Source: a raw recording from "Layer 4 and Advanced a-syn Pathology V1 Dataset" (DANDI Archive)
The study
Alpha-synuclein preformed fibrils, which seed Lewy-like aggregates, were injected into mouse primary visual cortex (V1). Neuronal calcium was then imaged in living mice, in layer 4 at 3-6 months after injection and in another mouse line at an advanced stage.

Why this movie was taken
It is one of many recordings collected to follow V1 activity during visual stimulation and spontaneous runs; nobody chose it for what it shows. Scnn1a-Cre:GCaMP8s mouse 1151, 3 months after injection; the file does not say whether it received fibrils or was a control. The run is labelled DG, read as drifting gratings; stimulus times are not stored. Two-photon imaging of GCaMP8s, mainly in layer 4 excitatory neurons, which brightens when they fire and does not label aggregates. Left: fluorescence. Right: rise above baseline (dF/F, each pixel's 30th percentile in this clip), black 0% to white +82%; fine speckle is noise and embossed edges are tissue motion. The clip covers 59.6 s of a longer run: 150 frames, 0.4 s apart, each averaging 4 raw frames (10 per second), so fast events are blurred. Frames are rigidly aligned, smoothed and shown at fixed contrast. No scale; orientation may be rotated or mirrored.

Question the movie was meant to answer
Which cells in this field change in calcium during the run, when, how often, and are the changes shared between cells?

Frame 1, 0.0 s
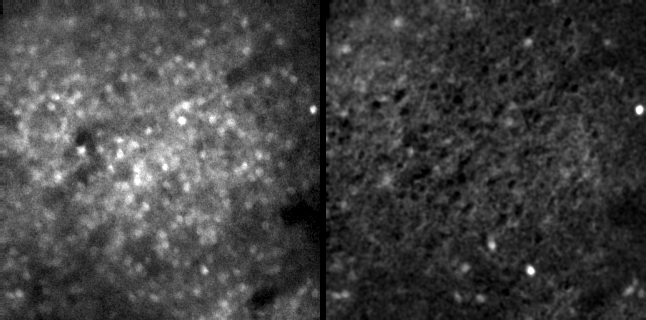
Layer 4 of mouse primary visual cortex has only a few neurons carrying strong calcium signals in this first frame, although the diffuse background of neurites and out-of-focus cells is raised by about a fifth. Layer 4 is the main cortical target of visual thalamic input. Its densely packed excitatory neurons fire when a stimulus suits their receptive field and orientation preference, and they are held sparse by local inhibition. Spikes open voltage-gated calcium channels, and GCaMP8s reports the calcium that enters; its signal decays more slowly than the spikes themselves.

The raw fluorescence shows many small labelled somata within a glow of out-of-focus neurites and cells, interrupted by unlabelled gaps that are probably blood vessels. Resting brightness reflects expression and focus as well as activity, so many of the brightest somata are not the active ones. Against baseline, two compact somata far apart stand out, one near the field's edge, with a weaker third and a few faint ones. In the close-up, many soma-sized spots lie at or below baseline, so those cells are probably silent now and brighter at other times, though slight focus shifts could contribute.

The run tests which neurons respond, how often, and whether together. Stimulus timing and fibril status are unknown, so neither drive nor pathology can be assigned.

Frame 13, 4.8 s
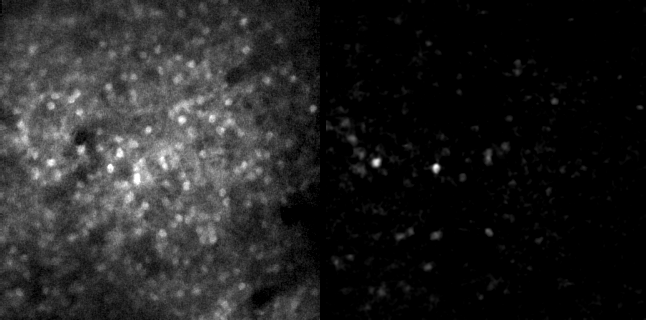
Activity in layer 4 passes from one small set of neurons to another, on top of a broader rise and fall in population activity. The two strongest starting neurons fade over the first seconds, probably because they stop firing and clear their calcium. A different neuron switches on at 1.6 s, holds until about 3.6 s and then decays. From 2.4 s, a chain of neighbouring somata brightens, joined by scattered cells at 3.2 s. A central neuron climbs more gradually, reaching its maximum around 4.4-4.8 s, and by 4.8 s only it and one member of the chain remain strong.

The diffuse signal swells to about 23% above baseline at 2.4-3.2 s and collapses below baseline by 4.8 s. This probably reflects shared synaptic drive reaching dendrites, axons and out-of-focus cells, though a focus shift could contribute. The staggered onsets suit neurons with different tuning or spontaneous ensembles; without stimulus times, the movie cannot separate them.

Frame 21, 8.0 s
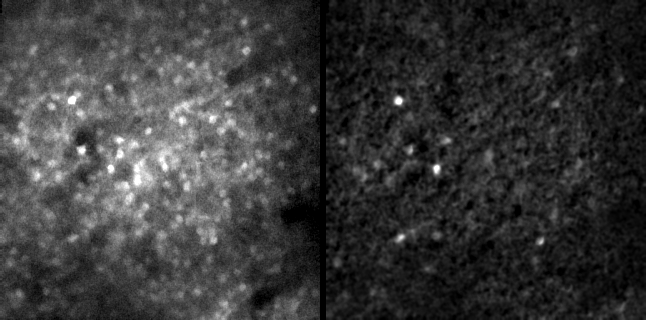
Layer 4 goes through a lull and then switches on again, with one half-decayed neuron climbing back and several others joining it. From 4.8 to 6.8 s, the central neuron falls to about a third of its peak and its partner in the chain fades too, while almost no other cell rises. Their decline takes more than a second. In layer 2/3 of mouse V1, the jGCaMP8s signal halves in a median of 0.14 s after gratings end, and in under 0.7 s in the slowest cell [PMC10060165], so these neurons probably kept firing at a falling rate.

Between 6.8 and 7.6 s, the central neuron recovers before it has reached baseline, and a previously quiet neuron becomes the strongest in the field, visibly brighter in raw fluorescence too. Weaker cells rise beside the vessel-like gap and farther away, while the chain member stays weak. One distant neuron had begun climbing by 6.4 s, so onsets are not all simultaneous.

The diffuse signal rises with this group and persists at 8.0 s, again suggesting shared input, though small tissue shifts may add to it. The partial overlap with the earlier group argues against a fixed ensemble; a new grating or spontaneous drive could explain it.

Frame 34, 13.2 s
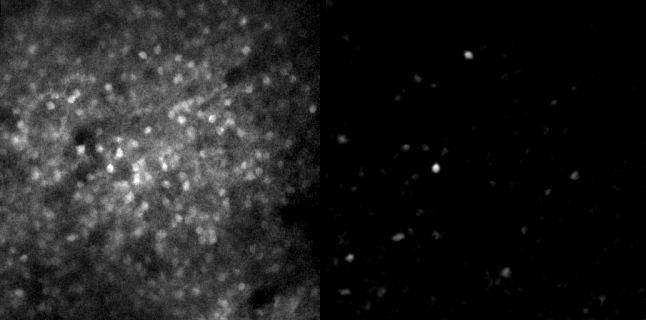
Layer 4 hands its strongest activity to a partly new group, while the central neuron stays elevated and climbs to a third maximum. The neuron that led at 8.0 s is about a third lower by 8.8 s, then declines gradually and stays detectable until nearly 12 s, so it probably kept firing at a falling rate. The central neuron dims to about half through 9.6 s without reaching baseline, then climbs by 11.6 s and is strongest around 12.4 s. Its maxima, near 4.5, 8 and 12 s, could reflect repeated drive from a grating sequence riding on sustained firing, but three are too few to establish a rhythm. The neuron that was active at 1.6-3.6 s also returns from about 9.6 to 12 s.

The diffuse signal swells at 10.4 s, before the new somata are brightest, though some edges suggest tissue movement then. By 11.6 s a distant neuron and one near the field's edge are strong, and another cell joins at 12.4 s: shared input may prime the population, but only some neurons respond strongly.

At 13.2 s the diffuse signal falls below baseline almost everywhere, and raw fluorescence dims too. Loss of neuropil activity could contribute, but a drop this uniform could also be a focus or illumination change, so it cannot be read as inhibition.

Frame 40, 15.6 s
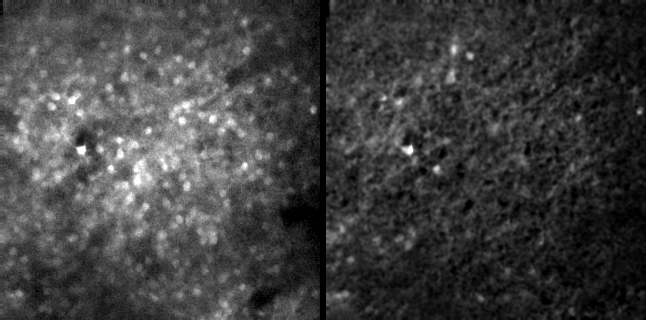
Layer 4 recovers from the field-wide dip and then recruits a new set of neurons while two earlier responders fade. The two strongest cells at 13.2 s stay bright through about 14.8 s and dim slowly, too slowly for GCaMP8s decay alone, so they probably kept firing at a lower rate.

Between 14.8 and 15.2 s a neuron beside the vessel-like gap jumps to become the strongest in the field. Raw fluorescence brightens too, which suggests a burst of spikes, although movement of the vessel edge may exaggerate it. By 15.6 s more cells join, including one at the field's edge and two spots linked by a faint streak, possibly somata with a dendrite between them.

The diffuse signal returns on one side of the field first: at 13.6-14.0 s that flank is back at or above baseline while the other is still about 8% below it on average, then the rest follows. The somata hold their positions during this one-sided return and shift sideways only from about 14.4 s. Neuropil activity that starts in one part of the cortical map is therefore a better explanation than sideways movement, though a tilt in depth is not excluded. The further rise at 15.6 s, alongside new somata, could mix shared input with movement.

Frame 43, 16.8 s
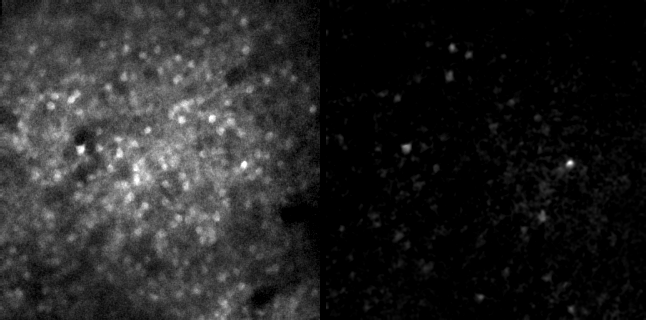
Layer 4 shifts its strongest activity from the neuron beside the vessel-like gap to one on the opposite side of the field. The vessel-side neuron weakens steadily from 15.6 to 16.8 s and a nearby cell almost vanishes, consistent with slowing or ended firing and calcium clearance. The other neuron is faint at 16.0 s, jumps by 16.4 s and leads at 16.8 s, with raw brightening too; a weaker cell near it appears at 16.4 s. Three somata near the field's edge fade more slowly, so they overlap both phases. This again looks like staggered recruitment, not one synchronous ensemble.

The edge cell I reported at 15.6 s is gone by 16.0 s, so movement may have exaggerated it; the supposed dendritic streak also disappears, leaving separate somata.

At 16.8 s the diffuse signal again drops across the field within 0.4 s while somata stay in place. Reduced neuropil activity may contribute, but a small focus or illumination change could do the same, so inhibition cannot be inferred.

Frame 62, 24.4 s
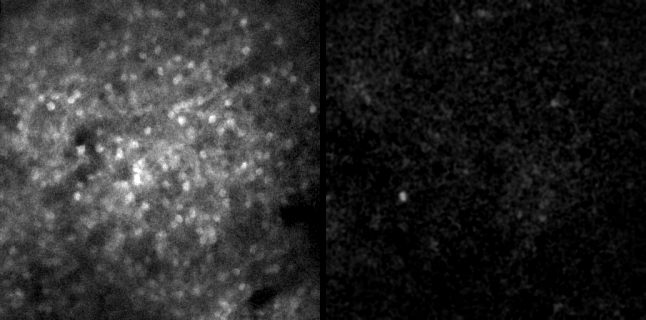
Layer 4 recruits two further groups of neurons in turn, then settles until one neuron remains clearly active. The 16.8 s leader falls to about half by 17.6 s but stays detectable, with a small second rise near 20 s, while its weaker neighbour strengthens and stays active through 19.2 s. At 18.8-19.2 s a pair of adjacent somata, another cell near them and a distant neuron near the field's edge have switched on, some brightening in raw fluorescence too. Most fade by 20.8 s, while a cell at another edge that rose at 20.0 s persists until about 22.4 s.

By 22.0 s a different neuron dominates, with a weaker partner nearby. It declines through 24.4 s, outlasting the partner; this slow fall suggests continued firing at a falling rate, or a large calcium load being cleared.

The diffuse signal shows a small swell at 18.8 s, confined mainly to the part of the field holding the adjacent pair, collapses at 20.8 s and returns by 21.6-22.0 s. Collapses at 13.2, 16.8 and 20.8 s are roughly 4 s apart, which would suit a repeating visual drive with changing responders. Focus shifts could still contribute, and without stimulus times the link remains a guess.

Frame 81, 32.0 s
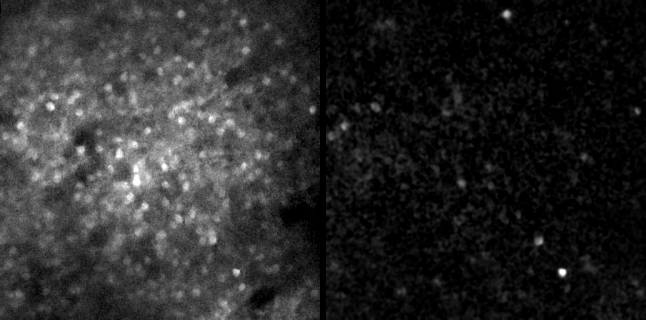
Layer 4 falls into a deep lull, then recruits a scattered group from which two neurons develop unusually sustained activity. The 24.4 s survivor fades until barely detectable at 26.8 s, when nearly the whole field is below baseline. One neuron near the lower vessel-like gap is already faintly rising then.

By 28.0 s this neuron is joined by a distant one near the field's edge, two on the opposite flank and one among the brightest resting somata. One flank cell is gone by 29.6 s, whereas the gap-side neuron keeps climbing through 31.2 s and stays strong at 32.0 s, with clear raw brightening. Several seconds at this level imply repeated firing, not slow decay from one burst. Its distant partner peaks at 30.0 s and has lost about a third of that by 32.0 s, as a neighbour strengthens.

The diffuse swell at 29.6 s carries embossed edges, so movement probably contributes; the sustained somata outlast it. The low at 26.0-26.8 s comes more than 5 s after the previous deep one, so a 4 s rhythm is at best loose here. The sustained firing outlasts more than one such cycle, so it does not simply follow each swell.

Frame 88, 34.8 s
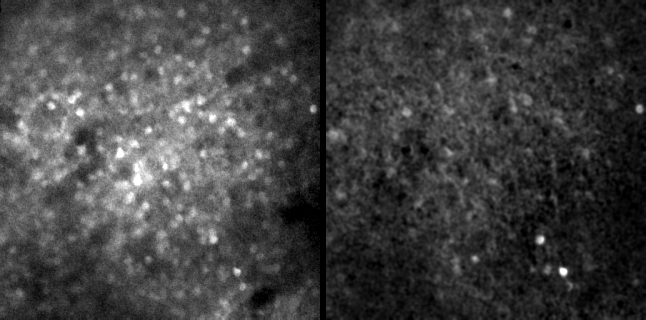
Two neighbouring layer 4 neurons keep firing while much of the population falls quiet and then reactivates around them. The neuron by the lower vessel-like gap has now been elevated for almost 7 s, and its neighbour strengthens at 32.4 s. Both stand out through the field-wide low at 33.6 s and are strong again at 34.8 s, so they probably receive or generate drive the others lack. The distant partner near the field's edge instead fades to a trace by 33.6 s and recovers only weakly.

From 34.0 s a different edge neuron climbs steadily, with raw brightening; it is one of the two that led the field at 0.0 s, so it returns after a long silence. A few moderate responders appear on the opposite flank and centrally. The diffuse signal returns on that flank first while the somata hold position, then everywhere, which suits regional input. Dark-rimmed spots and a slight shift of the somata at 34.8 s indicate tissue movement, so the weakest new cells are uncertain. The low at 33.6 s follows a shallower one at 30.4 s, so the lows come 3-4 s apart here, near the rhythm suspected earlier.

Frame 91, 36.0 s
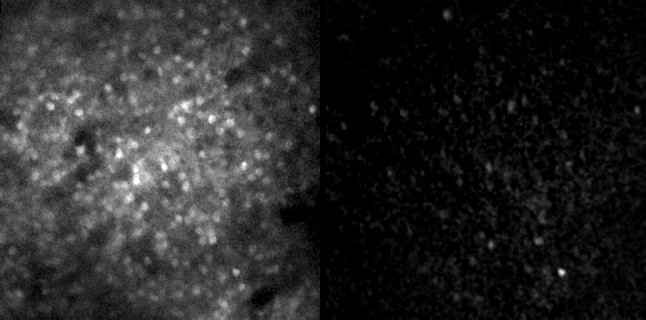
Layer 4 falls quiet again, leaving the neuron by the lower vessel-like gap as the only strongly active cell. It has been elevated for about 8 s, so repeated firing is still the best explanation, although its calcium rise falls by roughly 40% between 35.2 and 36.0 s. Its neighbour stays strong through 35.2 s and then falls to half or less in the same interval. The two neurons therefore wind down together at first, with the neighbour losing relatively more; this fits partly shared drive as well as independent decline. The edge neuron that had been climbing fades from 35.2 s and is almost gone by 36.0 s, probably because its firing stopped and calcium cleared. A cell at another edge becomes visible at 35.2 s and lingers weakly.

Most weak responders from 34.8 s fade, and the dark-rimmed spots vanish, supporting movement as part of that earlier pattern. The diffuse signal weakens by 35.6 s and collapses within the next 0.4 s, with raw dimming; reduced neuropil activity or a focus change could explain this. It returns only to about baseline, well above the low at 33.6 s, so this is the end of a swell, not yet another deep low.

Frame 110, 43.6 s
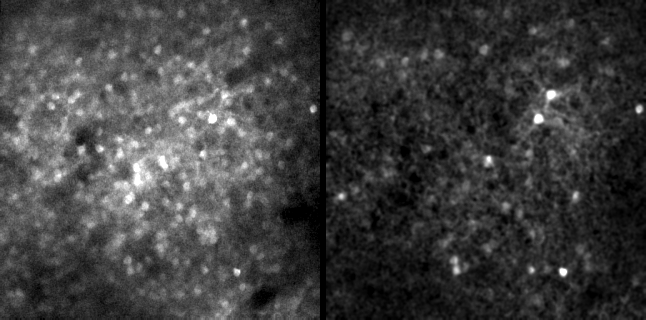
Layer 4 stays largely quiet for about 6 s, then recruits two neighbouring neurons near the upper vessel-like gap in one of its most intense local onsets so far. The neuron by the lower gap dims in the field-wide low at 37.2-37.6 s, about 4 s after the last deep low, recovers by 38.4 s, peaks near 39.6 s and stays strong through 43.6 s. Elevated for most of nearly 17 s, it must be firing repeatedly, though its drive is unknown. Meanwhile a close pair of somata fluctuates weakly from 40.0 s, and a neuron at the field's edge rises at 41.2 s, peaks near 42.4 s and holds most of that level.

The two neighbours switch on in sequence: one at 43.2 s, already with fine processes around it, and the other at 43.6 s, with obvious raw brightening. The processes radiating around both are probably dendrites filling with calcium, from spikes propagating back from the somata, from synaptic input, or both, which suggests intense bursts. A central neuron, different from the one active early in the clip, and the edge neuron that led at 0.0 s rise too, as the diffuse signal swells, so shared input is likely; a focus shift could add to the diffuse part, but not readily explain such bright somata.

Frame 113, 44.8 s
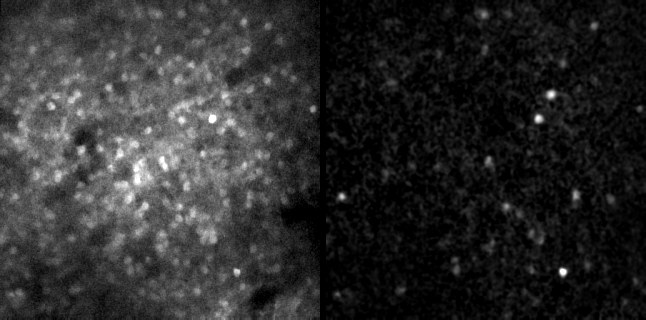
The burst in the two neurons near the upper vessel-like gap ends, and layer 4 returns toward quiet with each active cell decaying at its own rate. Both neighbours are still intense at 44.0 s, with short processes leaving their somata, which supports the dendrite reading. Measured above local background, these processes peak at 43.6 s, fall to about a third of that by 44.4 s and to a fifth by 44.8 s, while the somata stay within about a tenth of their 44.0 s peak. The loss is therefore more than a fall in background. Somatic calcium decays only about 1.5 times more slowly than that of a nearby dendrite after a spike [PMC6664352], so faster dendritic clearance alone is unlikely to explain several hundred milliseconds. The somata probably kept firing at a lower rate that left too little dendritic signal to see; a small focus change could also hide thin processes.

The central neuron fades more steadily, and the edge neuron on the pair's flank collapses to a trace by 44.4 s, so its firing probably stopped first. The neuron at the opposite edge and the one by the lower gap barely change; the latter's long firing continues through another population onset and decline.

The diffuse signal falls in steps rather than in one frame, which suits fading neuropil activity, but a focus change is not excluded.

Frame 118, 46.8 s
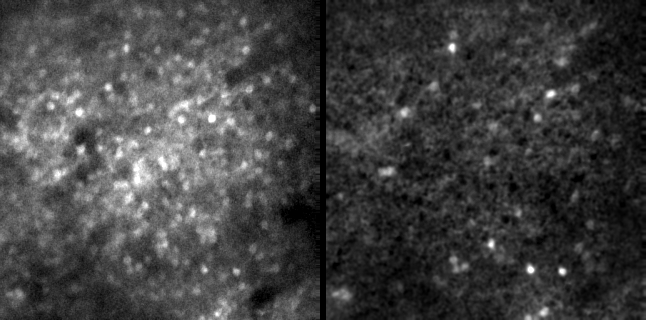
Layer 4 recruits a new scattered group one cell at a time, while the upper-gap pair rebounds, mainly in one member. A broad spot, perhaps two touching somata, switches on at 45.2 s and holds. A neuron in the lower field follows at 45.6 s, and a cell close to the long-active lower-gap neuron climbs from then until it rivals it at 46.8 s; this is the strongest inner neuron of the opening frame, active again. A neuron in the upper field rises from 46.0 s, and one above the small dark gap on the opposite flank from 46.4 s, both with raw brightening. These ramps suggest spikes accumulating over several hundred milliseconds or more, not one volley.

The upper-gap pair fades through 46.0 s without switching off. At 46.4 s one member regains most of its peak and the other brightens only a little, so they still share some input but are not locked together in strength. The opposite-edge neuron decays to a trace, while the lower-gap neuron weakens by about a quarter.

The diffuse signal jumps at 45.2 s, well before most new somata peak, which could reflect shared input or refocusing.

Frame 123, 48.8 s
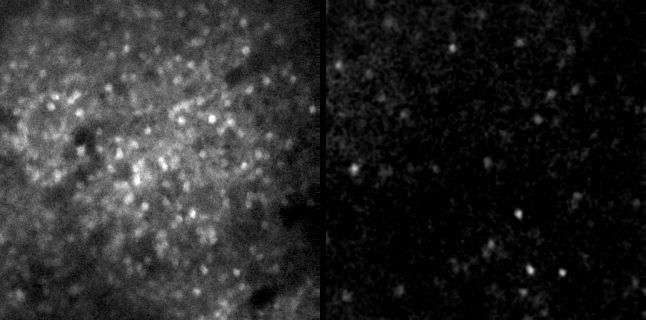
Layer 4 adds another scattered set of neurons, then the population falls back toward quiet while a few cells keep firing. The upper-gap neuron that had rebounded most strongly loses roughly a third of its rise by 47.2 s and fades further to 48.8 s, and the broad spot fades too, so their firing probably slowed or stopped. By 47.6 s a neuron on the opposite flank, one in the upper field and one just below the lower-gap pair are active. The last is already dimming at 48.0 s, whereas the flank cell persists through 48.8 s. Another lower-field neuron climbs gradually, standing out most at 48.4-48.8 s, after the others have peaked.

The two lower-gap neurons, including the long-active one, are intense through 47.6 s and then weaken without switching off. The upper-field neuron that switched on at 46.0 s fades along with a faint streak above it, possibly a dendrite or a second soma.

The diffuse signal declines over about 1.2 s, from 47.6 to 48.8 s. Waning neuropil activity fits, but raw dimming leaves a focus change possible; cells surviving this low probably still have elevated calcium.

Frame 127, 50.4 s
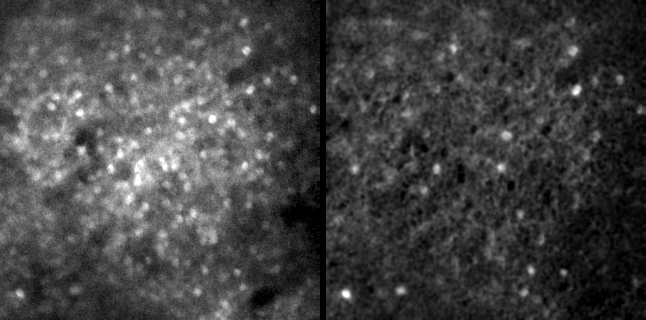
Layer 4 stays in a lull until 49.6 s, then brings in a largely new group of neurons as the earlier responders run down. The two lower-gap neurons and the lower-field cell dim gradually, consistent with firing that slows or stops while calcium clears. The flank cell is still strong at 49.6 s and weakens by 50.4 s. The upper-field neuron that had been fading levels off and holds a moderate signal through both low and recovery.

A neuron near the field's lower corner and one beside the upper gap jump between 50.0 and 50.4 s, both with raw brightening, probably as they start firing in bursts. A second cell near that gap climbs from 49.6 s, and several central somata sharpen by 50.4 s.

The diffuse signal returns at 50.0 s and swells as these cells peak, which fits shared input. Dark spots beside some central somata suggest tissue movement, so those weaker responses are less certain.

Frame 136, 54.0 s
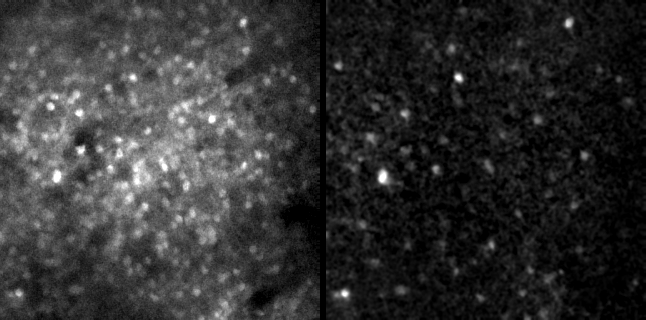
Layer 4 goes through its largest shared activation so far, then thins to two well-separated neurons that keep firing as the rest quiets. At 50.8 s the diffuse signal reaches about 31% above baseline, and by 51.2-51.6 s some thirty somata stand out, against about two in the quietest moments. By 51.2 s the upper-gap cells have weakened, while a second upper-field neuron, new at 50.8 s, and one beside the small dark gap are strong, with a close pair in the lower field and many moderate cells. The gap-side cell and lower pair then fade, probably as their firing slows and calcium clears.

A neuron below the small gap starts faintly at 51.6 s and jumps by 52.0 s, with clear raw brightening. It and the new upper-field neuron stay intense through 54.0 s, implying repeated spiking; a short streak beside the former could be a dendrite. A top-edge neuron peaks near 51.6 s, fades, then reactivates at 54.0 s, despite falling diffuse signal.

The diffuse signal falls, partly returns at 52.8 s and falls again. Shared input probably starts this group but does not set each cell's duration. A small tissue shift accompanies the 50.8 s rise, so the weaker responses then are uncertain.

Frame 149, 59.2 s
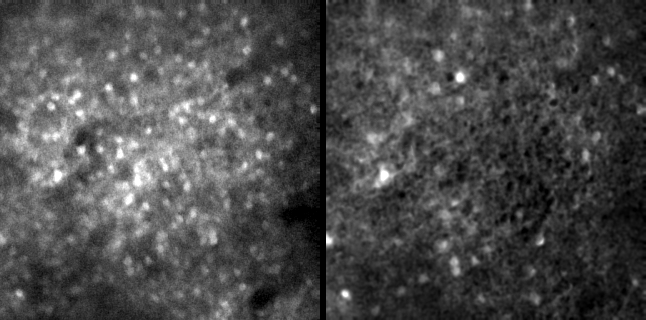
Layer 4 passes through another lull and ends with renewed recruitment, while the second upper-field neuron stays active throughout. It has been strong since 50.8 s and survives the field-wide lows at 54.4-54.8 and 57.2 s, so it is probably still spiking repeatedly. The neuron below the small gap also stays on: its local signal falls by roughly 40% between 54.4 and 57.2 s, recovering briefly near 56.4 s, and strengthens again from 58.0 s with raw brightening. The two neurons thus share a long active period, but the second fluctuates more. The top-edge neuron fades away, while the lower-corner cell dims and later recovers.

By 58.0 s a close lower-field pair appears, and a cell at the near edge, rising from 57.2 s, is strong. Faint streaks around the gap-side neuron could be dendrites. From 58.0 to 58.8 s the diffuse signal rises mainly on that neuron's side, by about 15-20%, while the far lower flank reaches only 1-7%. The somata hold position during this, so it suggests regional neuropil drive rather than sideways movement. The swell spreads across the field at 59.2 s, when dark-rimmed somata do indicate movement. Across the clip, neurons overlap in shifting combinations rather than one synchronous ensemble.

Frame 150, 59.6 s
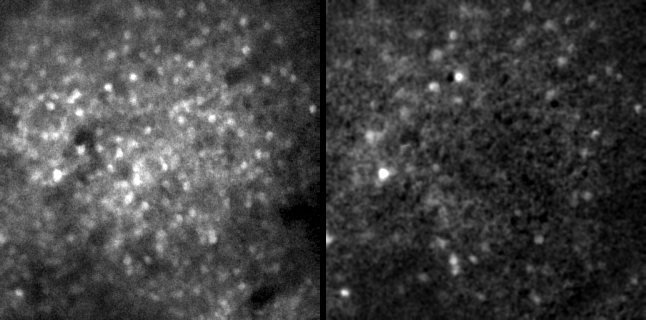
Layer 4 starts to quiet again as the clip ends, but its two strongest neurons stay active. The neuron below the small gap remains intense in its soma, while the thin processes around it at 59.2 s become much fainter within 0.4 s. Unlike in the upper-gap pair at 44.4 s, the tissue moves between these two frames and the diffuse signal falls, so the fading cannot be read as dendritic calcium leaving.

The second upper-field neuron also stays strong, now almost 9 s after its rise, which implies continued spiking. The near-edge cell weakens slightly and the lower-corner neuron dims slightly, while the close lower-field pair persists. A cell beside the upper-field neuron sharpens, but the dark rim on that neuron shows tissue displacement there, so this may not be new firing.

The clip thus ends as it ran: individual neurons outlast shared swells, each with its own duration.

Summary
Layer 4 excitatory neurons receive thalamic and local cortical input. Spiking opens calcium channels, and GCaMP8s reports the calcium that enters. Over 59.6 s, activity stayed sparse and moved among scattered neurons. A central neuron rose at about 2.8 s and stayed elevated to about 16 s, with maxima near 4.5, 8 and 12 s. A neuron beside a vessel-like gap jumped at about 15.2 s, and further groups followed at 19-22 s. The lower-gap neuron rose near 27 s and stayed elevated for more than 20 s, so it probably fired repeatedly. Two upper-gap neighbours switched on 0.4 s apart at 43.2 and 43.6 s. The largest shared activation came at 50.8-51.6 s. After it, a second upper-field neuron and one below the small gap stayed active to the end, the latter fluctuating more. Diffuse signal swung from 9% below to 31% above baseline. These swings follow a loose 4.0 s rhythm, which also dominates the three other grating clips examined, one of them from this mouse, but neither of two spontaneous clips. The rhythm is therefore probably imposed by the stimulus.

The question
The movie answers this largely. About 87 somata change clearly, with a median of six active per frame, about two in the quietest lows and some thirty at 51.6 s. About half have one episode and half two or more; half have a longest episode of at least 5-6 s. Compare 0.0, 15.6, 36.0, 48.8 and 59.6 s. Both leaders of the opening frame return: one at 34.8 and 43.6 s, the other from about 45.6 s and still bright at 48.8 s. Changes are partly shared. Soma onsets cluster at one phase of the 4 s cycle, as expected if gratings set the timing, but membership and duration differ, and a typical pair of cells is barely correlated (median about 0.0-0.1). The swells are probably largely neuropil: in layer 2/3, gratings drive neuropil more reliably than somata, and its fluctuations are shared over at least 200 µm [PMC5519560]. Several began on one side while the somata held position. Focus changes may add to them, and weak cells remain uncertain. Without stimulus times, no response can be assigned to a particular grating.

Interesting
1. The lower-gap neuron stayed elevated through several field-wide lows and cycles of the 4 s rhythm. It could have sustained input, broad tuning or raised excitability. Nine months after fibril seeding from the striatum, layer 2/3 somatosensory neurons are overactive and more synchronous [PMC8643497], but this mouse's fibril status is unknown and abnormal calcium handling is unsupported. I am confident in the duration, not the cause. Aligning full-run traces to stimuli and comparing control with fibril-injected mice, ideally with targeted electrophysiology, would test this.

2. The upper-gap neighbours switched on within 0.4 s, and both rebounded at 46.4 s, one much more strongly. They may share input but differ in tuning or inhibition. I am fairly sure of the sequence, but one event does not establish coupling. Correlations over repeated trials, with neuropil subtracted, would test it, and paired recordings could look for connections.

3. Around that pair, fine processes fell to about a third of their peak between 43.6 and 44.4 s while the somata stayed bright. Somata clear calcium only about 1.5 times more slowly than nearby dendrites [PMC6664352], so continued weaker firing that barely shows in dendrites is more likely than clearance alone. Confidence is low to moderate, because this is one event and a focus shift could hide thin processes; the similar fading at 59.2-59.6 s coincides with movement. Faster, higher-magnification imaging with a calcium-insensitive structural marker would separate these explanations.

